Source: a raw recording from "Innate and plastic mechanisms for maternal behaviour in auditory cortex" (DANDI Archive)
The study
Mouse pups away from the nest emit ultrasonic distress calls, and virgin females can learn to retrieve them while co-housed with a mother and litter. The authors imaged calcium in excitatory or inhibitory neurons of female auditory cortex during sound playback, asking how much of the cortex's sensitivity to calls is innate and how experience and oxytocin shape it.

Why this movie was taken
It is one of many recordings made to compare sound responses across stages of co-housing (naive, first retrieval, later). This C57BL/6 virgin was imaged in vivo 24 h after she first retrieved pups. Pup calls morphed in tempo (changed interval between syllables) were played; the session name suggests versions of call 61f, listed as prototypical, but sound times are not stored. Two-photon imaging, one grey panel: excitatory neurons carry a calcium indicator (type not recorded) and brighten as calcium rises with firing. Frames are about 0.26 s apart; the clip is 59 s, raw frames 1097-1330 of 2020, with its clock restarted at 0. A 3-frame running mean (0.8 s) blurs fast events; smoothing is slight, contrast fixed, gamma 0.7. Motion and bleaching are uncorrected. Scale is not recorded; the picture may be rotated or mirrored. It was not chosen for its content and may be uneventful.

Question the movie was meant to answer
Which excitatory neurons, if any, change brightness while tempo-morphed calls are played, when, and how strongly?

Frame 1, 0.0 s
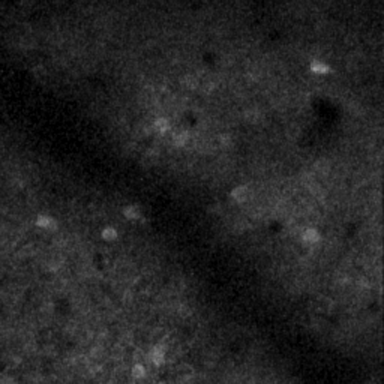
Excitatory neurons of the auditory cortex, probably in layer 2/3, sit here in a mesh of dendrites and axons. Sound reaches them through thalamic and local cortical synapses, and inhibitory neurons, unlabelled here, limit how many fire. Each spike opens voltage-gated calcium channels; calcium binds the indicator and the soma brightens, typically within a few hundred milliseconds and fading over about a second, so brightness is a slow readout of firing. The experiment asks whether these cells, a day after this female first retrieved pups, respond to a pup call whose syllable interval is altered, that is, how tightly they are tuned to call tempo.

At this moment only about ten somata stand out from the diffuse neuropil glow, which fits the sparse firing known for superficial excitatory neurons. A broad dark band crossing the tissue is probably the shadow of a surface vessel whose blood absorbs light, and the smaller dark spots may be vessels in cross-section or unlabelled cells. One evenly filled, round soma beside the band may have indicator in its nucleus, often a sign of strong expression. A single frame cannot separate high resting fluorescence from recent firing, so these cells serve as the baseline for later change.

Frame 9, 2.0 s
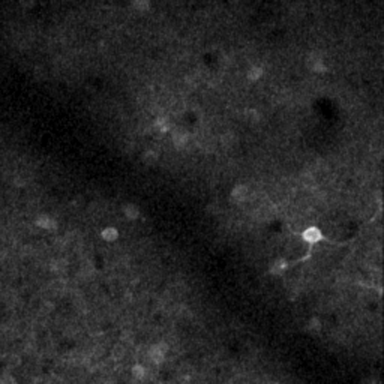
A few excitatory neurons fire here one after another, rather than the whole population firing together. The soma on the far side of the vessel shadow stays near baseline until about 1.3 s, then brightens steeply by 2.0 s, probably after a burst of spikes. Its cytoplasm becomes a bright ring around a nucleus that looked evenly filled at rest, as expected if calcium enters through the surface membrane and reaches nuclear indicator a little later. Calcium now also outlines its dendrites.

A process below it, ending at a small bright spot on a faint round body, had already lit by 0.8 s. Back-propagating spikes should load soma and dendrites almost together, and here the round body brightens with the process while the bursting soma is still at rest. The simpler reading is therefore a neighbouring neuron, mostly out of the focal plane, whose dendrite merely meets this cell in projection; a local dendritic calcium event remains possible.

Another neuron, near the top, peaks around 1.0-1.3 s and then fades. The brightest cell at the start also dims, so its initial brightness probably included recent firing. Without sound times, call-driven and spontaneous activity remain indistinguishable.

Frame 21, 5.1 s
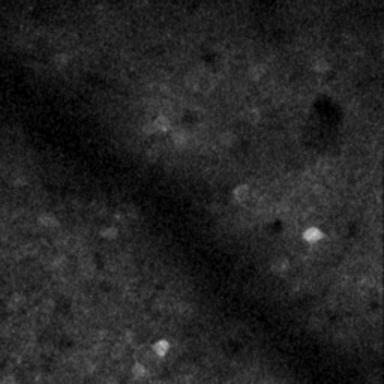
The strongly active neuron finishes its burst and begins clearing calcium. Its soma keeps brightening to about 2.6-3.1 s, clipping the display so the true peak is hidden, and then decays, though it is still well above its early level at 5.1 s. Its dendrites fade sooner, mostly by 3.6-4.1 s, as expected if thin processes, with more membrane per volume, pump calcium out faster. The ring disappears as the nucleus catches up with the cytoplasm and, once clipping ends, the nucleus is again at least as bright as its surroundings, as it was at rest. This fits a cell that holds indicator in its nucleus and whose nuclear calcium briefly lags the cytoplasm.

A second neuron, across the vessel shadow, starts rising near 3.1 s, peaks around 3.6-4.1 s and only partly declines. One of its neighbours changes little, but another, normally dim, emerges weakly with it at 3.6-4.1 s and fades by 4.6 s. Firing is thus cell-specific in the main, with perhaps one weakly co-active partner, rather than a volley shared by the field.

Several dimmer somata fade while a vessel profile enlarges, so a small focal shift may contribute to these fades and to the dendritic loss.

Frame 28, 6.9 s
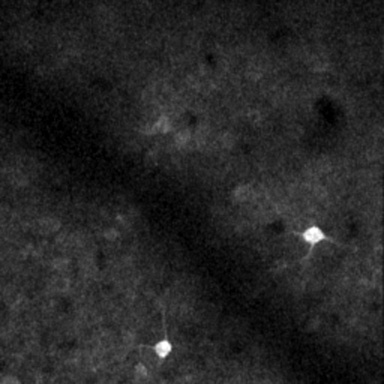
Two excitatory neurons on opposite sides of the vessel shadow now fire almost together, whereas their earlier bursts began about one second apart. The first cell clears calcium until about 6.1-6.4 s. The second interrupts its clearance with a small rise at 5.1-5.6 s, probably a few spikes, and then leads the new burst by about one frame: it is climbing by 6.4 s, the first cell by 6.7 s, and both rise steeply towards clipping at 6.9 s. Their dendrites light with the somata, as expected if back-propagating spikes open calcium channels along them. The branch below the first neuron joins its soma and fills strongly, yet the round body and spot that lit early in the clip stay dim, so that earlier signal more probably belonged to a neighbouring cell.

The vessel profile shrinks again, so a partial focal return may help reveal the dendrites, but most other somata stay flat or fade, so focus alone cannot explain the rise. Shared input, perhaps a call or spontaneous network activity, could drive both cells; chance coincidence of two very active cells remains possible.

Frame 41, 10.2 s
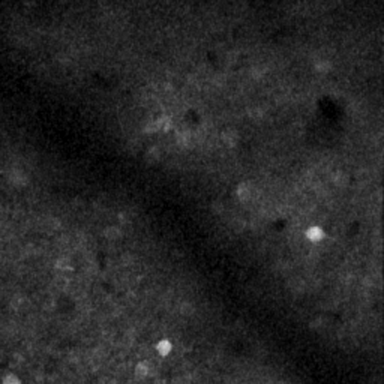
Both bursting neurons stop firing strongly and clear calcium in parallel. Their somata clip the display from about 7.2 to 8.4 s, then dim; by 10.2 s both are still well above the neighbouring cells, and the one with the upright branch has just stopped falling and begun to rise. This is the first joint rise and fall of the pair. The similar decays add little to the case for shared drive, because any two cells that stop firing at about the same time will clear calcium alike.

The dendrites again empty first: the upright branch of one cell is nearly gone by 7.9 s, and the thicker branch of the other lingers faintly to 8.7 s. The repeat fits faster extrusion from thin processes, although dim branches also sink into neuropil glow sooner and a slight focal shift could contribute. The slow somatic decay probably combines lingering calcium, slow indicator unbinding and perhaps a few late spikes.

Elsewhere, a short neurite segment lights by 9.7 s and persists at 10.2 s without an obviously active soma, so it may belong to an out-of-plane neuron. Most other cells remain quiet.

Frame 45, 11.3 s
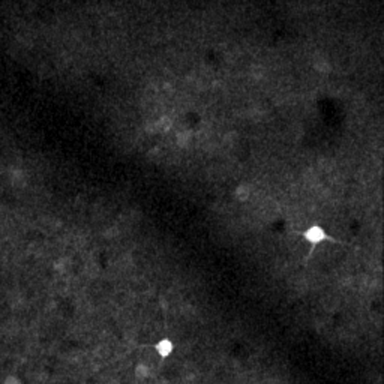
The two bursting neurons fire together again, their second joint burst, before their previous calcium load has fully cleared. The cell with the upright dendrite is already rising at 10.2 s and its partner follows by about 10.5-10.8 s; both clip the display by 11.0-11.3 s. This repeat, about four seconds after the first, is better evidence for shared drive than one coincidence, and the same cell led by about one frame both times. Repeated calls could impose such spacing, but so could slow spontaneous fluctuations or coupling through the local network, and two very active cells can still coincide by chance.

Calcium enters several dendrites of each cell alongside its soma; branches are faint at 10.5 s and clearer by 10.8-11.0 s. This near-simultaneous filling fits spikes back-propagating through the tree, although smoothing hides the exact order within a cell.

Neighbouring somata show no comparable rise. One beside the vessel shadow turns from filled to ring-like, more likely through tissue movement, since the whole field has slipped slightly sideways, than through firing. The isolated neurite segment fades by 10.5 s, so its signal was brief or left focus.

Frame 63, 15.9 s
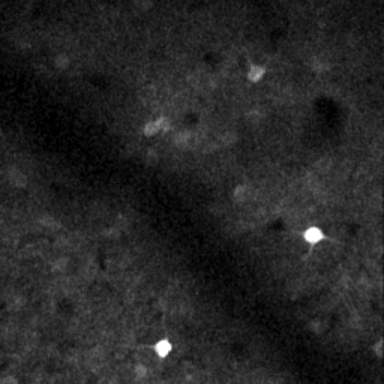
The two bursting neurons keep firing in renewed bouts, so their somata never return to baseline. Because the somata are clipped or nearly so, the dendrites, which empty sooner, show the bouts better. Branches fade in both cells at 12.0 s and refill by 12.8 s, including the long upright dendrite. The cells then separate: the neuron with several short branches keeps them loaded through 14.3 s, while the upright dendrite of the other is lost by then and its soma dims slightly by 15.1 s, before both cells' branches reappear at 15.9 s. Their drive is therefore at most partly shared, and bouts this close weaken the idea of a steady four-second rhythm.

A third neuron, near the top, lights abruptly between 15.4 and 15.9 s, with calcium reaching a short process, which fits a fresh burst. A soma cut by the field's edge, far from it, rises over the same frames, so the two may share input. Two adjoining somata beside the shadow brighten more gradually from about 14.3 s, through modest firing or focal drift; other faint somata changing appearance favour some drift. Whether calls recruited any of these cells remains unknown.

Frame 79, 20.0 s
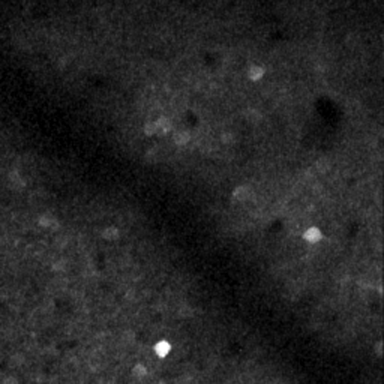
The two bursting neurons enter a lull and clear calcium, without another clear joint burst by 20.0 s. The neuron with the upright dendrite keeps that branch loaded at 16.6 s and loses it by 17.9 s, whereas its partner's branches are already thinning at 16.6 s and its soma dims steadily from clipping to about 18.7 s, then more slowly. The first soma still clips at 20.0 s, so its decay is hidden; a later end to firing, a larger calcium load or more indicator could explain why it stays brighter. This uneven ending again suggests at most partly shared drive.

The third neuron, near the top, peaks at about 16.1 s, then loses its lit process, fades until about 17.2 s and holds a modest level, consistent with one short burst. The soma cut by the field's edge follows the same course, peaking at 16.4 s and then holding a plateau, which modestly favours shared input to the two. A soma beyond the round vessel profile lights at 17.9 s and is nearly gone by 18.7 s, either a brief response or tissue movement. One dim soma, in the tissue across the vessel shadow from the top neuron, more than doubles between 19.5 and 20.0 s, probably through firing; the slightly clearer outlines of other somata could be focal drift.

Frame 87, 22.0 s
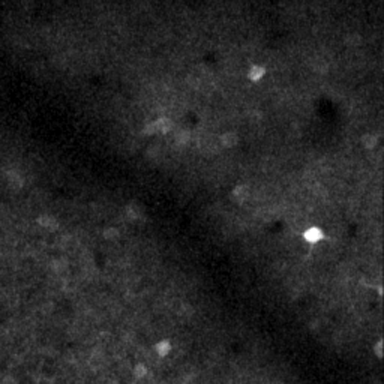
The neuron with several short branches now bursts alone while its former partner, the cell with the upright dendrite, keeps clearing calcium. This is the clearest separation of the two so far, so any drive they share is only partial; differing call preferences, local inhibition or independent spontaneous firing could all explain it. The bursting soma brightens sharply by 20.2 s and clips from 20.5 s. Three of its dendrites light by 20.2 s, as expected from back-propagating spikes, and thin by 22.0 s while the soma is still bright.

The partner drops from clipping to a moderate level within two seconds, without its branches refilling. Now that its decay is visible, it suggests firing has largely stopped and the accumulated calcium is clearing slowly.

The neuron near the top fires again, its signal growing by more than half from 21.2 to 22.0 s, and the soma cut by the field's edge rises in the same frames. These two also rose together near 16 s, so shared input to them is now plausible; sideways drift is too small here to explain both. A neurite of another cell at the edge stays lit, and a soma in the far corner beyond the top neuron brightens for about a second around 21.0 s. No call can be assigned to any of this.

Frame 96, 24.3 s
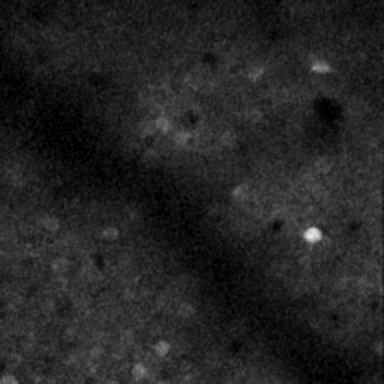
The neuron that burst alone stops firing strongly and clears calcium, repeating the order of its earlier bursts. Its lower dendrite remains visible to about 23.0 s, thins by 23.6 s and is nearly gone by 24.1 s, while its soma only then drops noticeably and stays the brightest in the field. Its former partner across the vessel shadow keeps dimming without refilling its branches, so no joint burst has returned.

Another soma, beyond the fading neuron near the top, emerges faintly from about 22.8-23.0 s and is clearly bright by 24.1-24.3 s. This climb of about one and a half seconds probably reflects sustained firing, although the nearby vessel profile also enlarges towards 24.3 s, so some of the rise may be tissue moving into focus. It begins as the top neuron fades, so these two neighbours are not driven together here.

The top neuron and the soma cut by the field's edge fade in parallel from their shared peak at 22.0 s, as calcium clearance after modest firing would produce, and the lit neurite at the edge goes dark by about 23.3 s. Without sound times, none of this can be assigned to a call.

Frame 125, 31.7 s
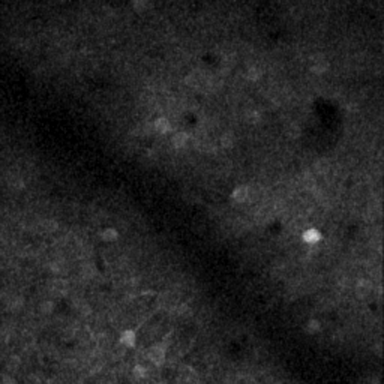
The repeatedly bursting neuron fires two more bouts. Its soma brightens from 25.3 s and clips from 25.9 to 27.1 s as its dendrites fill, as back-propagating spikes would produce. It partly clears by 28.7 s, then climbs again from 29.2 s to the edge of clipping at about 30.0 s with its branches lit once more, and dims again by 31.7 s. Its former partner, the cell with the upright dendrite, stays dim throughout, so the two cells no longer share bouts.

A ring-like soma across the vessel shadow, not the former partner, brightens at 26.6-27.1 s and falls to about half its peak by 28.2 s. It starts about a second after the burster and peaks as the burster's plateau ends, so one shared input pulse is unlikely to have driven both.

A neuron near the shadow's edge rises from 28.7 s, peaks near 29.5 s and fades by 31.7 s; it overlaps the burster's second bout, which may be chance. From 31.0 s another soma lights with a long oblique dendrite and peaks at 31.5 s, which suggests firing. A neighbouring soma, lying partly over the former partner's position, and several neurites begin to emerge at 31.7 s; a small focal shift could add to this, but the oblique-dendrite cell's abrupt rise is more than drift. No response can be tied to a call.

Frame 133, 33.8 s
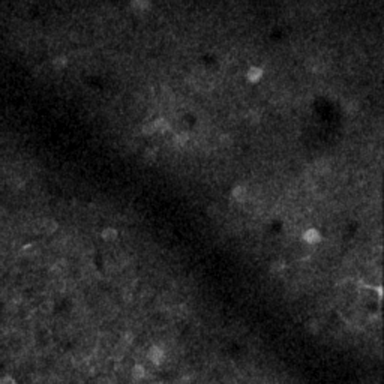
Activity now passes through several excitatory neurons in turn while the repeatedly bursting cell clears calcium. The soma with the oblique dendrite fades after 31.7 s as a neighbour brightens, peaks near 32.5 s with its own slanting branches lit, and loses most of them by 33.0 s. This neighbour overlaps the former partner in projection, but it sits slightly aside and has different branches, while the partner itself stays dim, so a new cell is firing. These staggered rises and falls favour cell-specific firing over focal shift.

Two widely separated neurons then light almost together. One at the field's edge begins by 32.3-32.5 s and is bright, with a thick process, by 32.8 s. The other, near the top, rises at 32.8 s; both peak at 33.3 s and dim somewhat by 33.8 s. The edge soma that rose with the top neuron at 16 and 22 s is a different cell and stays quiet, so sideways drift at the edge is not the cause, but neither is this a repeat of that pairing. Shared input, perhaps a call, could recruit both cells; one coincidence may be chance.

Below the dimming burster, the process with the round body and spot that lit early in the clip emerges again by 33.5-33.8 s. Body and process brighten together without a rise in the burster's soma, and they stayed dim during most of its bouts, so they most probably belong to a separate neuron.

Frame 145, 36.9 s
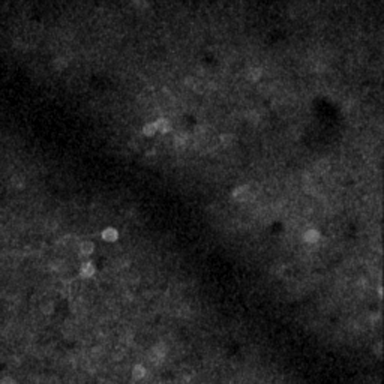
A small group of neighbouring excitatory neurons fires together across the vessel shadow from the repeatedly bursting cell. The soma nearest the shadow stays dim but visible until 36.4 s, then brightens sharply by 36.9 s, and a second soma two cell-widths away emerges with it. Thin processes light near both, consistent with back-propagating spikes. Because the first soma was already in view, focus alone poorly explains its jump. Between them, a ring-like neuron appears at 35.1-35.6 s, weakens and only partly returns, so it is not clearly part of this volley. Shared local or sensory input is plausible, but no call can be assigned.

Earlier activity subsides. The burster clears calcium steadily, while the process and round body below it brighten weakly once more at 35.1-35.8 s and then fade, still without any rise in the burster. The neuron near the top is nearly at background by 35.8 s. Around the cell with the thick process at the field's edge, extra branches show at 34.3 s and fade afterwards, either brief dendritic calcium or drift. Two adjoining somata beside the shadow brighten gradually after about 35.3 s, suggesting modest firing or a focal shift.

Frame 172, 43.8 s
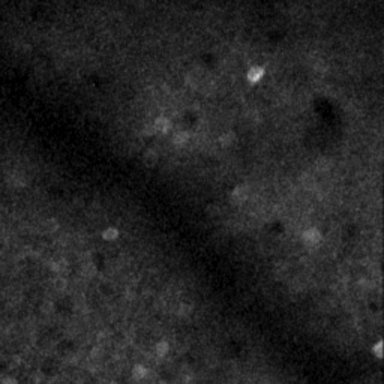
The small group across the vessel shadow finishes its volley, and activity moves to widely separated neurons. The group's second soma holds a peak from about 37.4 to 38.1 s, when calcium fills several branching dendrites, as back-propagating spikes would produce. The branches are gone by 39.2 s and the soma by 40.5 s. Its ring-like neighbour disappears by 39.2 s, and focal drift may speed both losses. The soma nearest the shadow declines to a plateau, then fires again, rising by more than half to 41.7 s. The former burster settles to a dim glow, with no new bout visible.

The neuron near the top fires three times: weakly near 40.3 s, again at 41.5-41.7 s, and most strongly from 43.3 s, far brighter by 43.8 s. The soma cut by the field's edge is silent at the first of these but rises with it at 41.5-41.7 s and again from 43.3 s. It is not the edge cell with the thick process that lit near 33 s; it is the one that rose with the top neuron near 16 and 22 s, so their repeated pairing makes shared drive likely, though not a call. The soma nearest the shadow joins only the middle event, so any wider input reaches different cells at different times.

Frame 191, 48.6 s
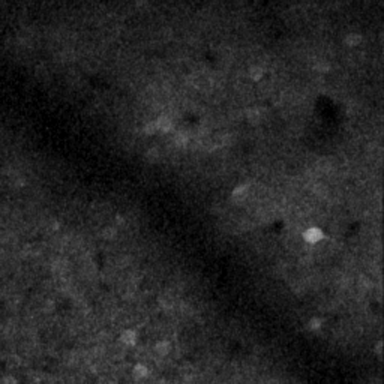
The repeatedly bursting neuron resumes firing after its long lull. Its soma stays dim through 45.6 s, then brightens sharply by 46.1 s along with its lower dendrite, as back-propagating spikes would produce. Its cytoplasm again briefly outshines the nucleus as it rises. The soma declines only a little to 48.6 s, with the lower branch still visible at 47.9 s, so further spikes probably extend the bout beyond one brief burst, although it stays well below the clipped peaks of the first half-minute.

The neuron near the top peaks at 44.5 s with short processes lit, then clears calcium over two to three seconds. The soma cut by the field's edge rose with it from 43.3 s but peaks about 0.7 s earlier, at 43.8 s, and then clears in parallel. A shared onset with different endings fits common input that each cell follows for its own time. Across the shadow, the persistent soma sinks toward background by about 46 s, probably as it clears calcium.

A soma in the far corner beyond the top neuron lights at 47.9-48.1 s and is dimmer by 48.6 s, probably a brief burst. A soma near the shadow's edge brightens twice, weakly at 44.8 s and more strongly at 48.4 s, and the oblique-dendrite cell begins to rise at 48.6 s. Activity again passes between cells, with no call identifiable.

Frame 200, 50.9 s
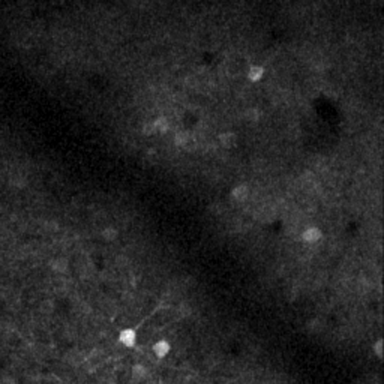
Two adjoining excitatory neurons across the vessel shadow fire in staggered order. The soma with the oblique dendrite brightens by 49.2 s with that branch lit; by 49.7 s the branch has faded and the soma has dipped. Its neighbour begins rising by 49.4 s, while the first cell is dipping, and reaches a plateau near 50.0 s. The first cell then fires a second, stronger bout: soma and branch brighten steeply at 50.7-50.9 s, as back-propagating spikes would produce, while the neighbour stays bright. Opposite changes in adjoining cells argue against focal drift as the main cause. By its position this neighbour is the upright-dendrite cell of the early pair, not the overlapping soma that followed the oblique-dendrite cell near 32.5 s, so the oblique-dendrite cell has no fixed successor.

The soma cut by the field's edge brightens gradually from about 50 s, and the neuron near the top jumps by 50.9 s. This renews their earlier pairing, with looser timing. The edge cell with the thick process, active near 33 s, stays silent, so the sequence seen then does not recur and a fixed chain of cells is not supported. No call can be assigned.

The repeatedly bursting neuron gradually clears calcium, its lower branch gone. Fine neurites emerging around the active pair may be their own dendrites, other cells' processes or a focal shift.

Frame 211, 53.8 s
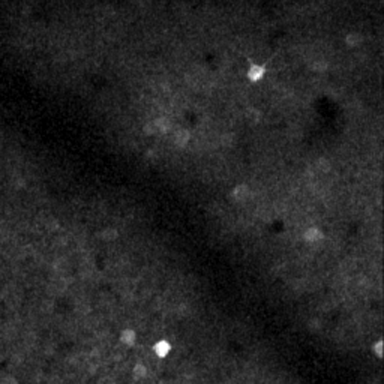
The neuron beside the oblique-dendrite cell takes over firing as that cell falls silent. The oblique branch is nearly empty by 51.5 s and its soma dims steadily, whereas the neighbour dips until 52.0 s, jumps at 52.2 s and clips by 52.7 s. Calcium fills an upright dendrite and a side branch with it, as back-propagating spikes would produce; both empty by 53.8 s while the soma still clips. The upright dendrite suggests this is the former partner of the repeatedly bursting cell, which keeps clearing calcium without joining in. The side branch reaches toward the fading neighbour, but proximity does not show a synapse.

The neuron near the top fires twice: its branches light at 51.5 s, it dims by 53.3 s, then soma and two branches brighten at 53.8 s. The edge cell also brightens modestly. A soma in the far corner rises by 52.7-53.3 s, probably the one seen at 47.9 s. These staggered bouts argue against a single population volley, and no call can be assigned.

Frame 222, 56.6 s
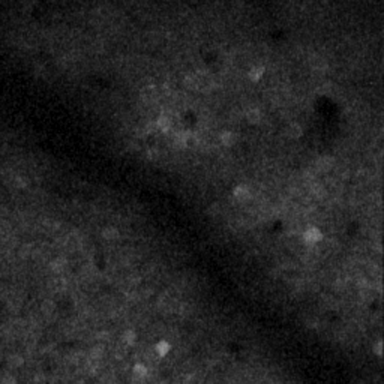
The most active neurons fall silent together and clear calcium, leaving only weak, brief activity. The cell with the upright dendrite dims steadily from clipping, with no branch refilling, and its oblique-dendrite neighbour sinks toward background. The neuron near the top stays bright to 54.3 s, then loses its branches by about 54.8 s and most of its somatic signal by 56.6 s. The edge and far-corner cells fade too. Parallel decays fit shared withdrawal of drive or simply bouts ending close together.

Two other neurons respond briefly in sequence: a ring-like soma near the cluster beside the shadow lights by 54.3 s and weakens by 55.3 s, when another beside the large vessel profile becomes clear, fading by about 56.1 s. Neither lights visible dendrites, so each probably fired only a few spikes. The repeatedly bursting neuron stays moderate and is slightly brighter at 56.6 s, perhaps from modest firing. Narrow vessel profiles lengthen or appear, however, so focal drift could contribute to these small changes. No call can be assigned.

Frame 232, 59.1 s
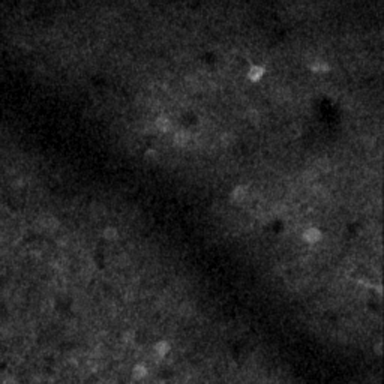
Activity returns after the lull in a few separated neurons, not as a population volley. The soma overlapping the upright-dendrite cell, the one active near 32.5 s, brightens at 56.8-57.3 s with a slanting branch and fades by 58.1 s, probably a brief burst. The neuron near the top sinks almost to background by 58.4-58.6 s, then jumps by 59.1 s, with its soma and a short process both bright, as a fresh burst and back-propagating spikes would produce. The soma beyond it begins to emerge by 58.4 s, slightly before the top neuron, and is brighter by 58.9-59.1 s. This is the cell that was bright at 0.0 and 24.3 s, not the far-corner soma active near 48 and 53 s. On both earlier occasions it and the top neuron changed in opposite directions, so a link between them is not supported.

A neurite near the field's edge is also clear by 59.1 s; it runs where the thick process of the cell active near 33 s lay, and the other edge soma stays dim. The upright-dendrite cell keeps clearing calcium. The repeatedly bursting neuron holds its slight rise to about 58.6 s and then dips, so weak firing from 56.6 s remains possible. The clip ends before the new signals decay. It shows sparse, repeated, mostly staggered firing, but without sound times cannot reveal tempo tuning.

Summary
Excitatory neurons of the auditory cortex sum thalamic and local input under inhibition and fire sparsely; in awake rats a sound drives fewer than 5% of auditory cortical neurons strongly at any instant [PMC2214813]. Spikes admit calcium, which brightens soma and dendrites and then is pumped out. Here a few cells fired in bouts of seconds while most stayed dim.

Two neurons on opposite sides of the vessel shadow dominated early. They burst about one second apart between 1.3 and 4.1 s, then together near 6.5-7.4 and 10.3-11.3 s, the upright-dendrite cell leading by about one frame both times, and then separated: one fired alone at 20.2-22, 25.3-27 and 29.2-30 s while its partner cleared calcium or stayed dim. Activity then moved to other cells: several in turn at 31-33 s, a small local group near 37 s, and the neuron near the top at 40-44.5 s. The early burster resumed more weakly at 46.1 s, and the upright-dendrite cell alternated with the oblique-dendrite cell at 49-53 s. After a lull, the top neuron fired again at 59.1 s. The top neuron and a soma cut by the field's edge repeatedly rose together, near 16, 22, 41.7, 43.5, 51 and 53.8 s. Dendrites lit with active somata and emptied first, as expected from back-propagating spikes and faster extrusion.

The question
This movie answers the question partly. It shows which neurons brightened and when, but not whether tempo-morphed calls caused it, because sound times are missing. The strongest changes were in the early pair, which clipped the display for much of 7-20 s. The top neuron, the oblique-dendrite cell and the edge somata changed strongly but briefly. In another recording of this mouse, at nearly the same site, the early pair was also very bright during pure tones, so their bouts need not be responses to calls. Clipping, gamma and small drift prevent reliable amplitudes.

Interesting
1. The early pair burst together twice, then separately. In two other clips of the same mouse, with morphed calls and with tones, their brightness was not positively correlated, so the joint bursts may be chance overlap of two very active cells. Confidence in the separation is high, in shared input low. Aligned sound times and silent periods over the whole recordings would test this.

2. The top neuron and the edge soma were strongly correlated here (r about 0.8) and more weakly in the other morphed-call clip (0.3) and the tone clip (0.4). They probably share some input that is not specific to calls, though each also fired alone. Confidence is moderate; brain state or movement could drive both. Face and running signals, and trial-shuffled correlations, would help.

3. Around 49-53 s, adjoining neurons sometimes changed in opposite directions and one took over as the other faded. This could reflect local competition through inhibition, or independent firing. Confidence is high that drift is not the main cause, but low for competition. Lagged correlations across many bouts, then paired recordings or interneuron silencing, would separate these.

4. The burster's nucleus looked filled at rest, appeared dim only while the cytoplasm rose steeply, near 2.0 and more weakly near 46.1 s, and then caught up. That fits indicator in the nucleus with calcium arriving late. Nucleus-filled neurons expressing a common indicator can show abnormal calcium signals [PMC9699699], so this very active cell deserves caution. Confidence is moderate, because light from above and below also fills the centre. A nucleus-excluded indicator would test it.

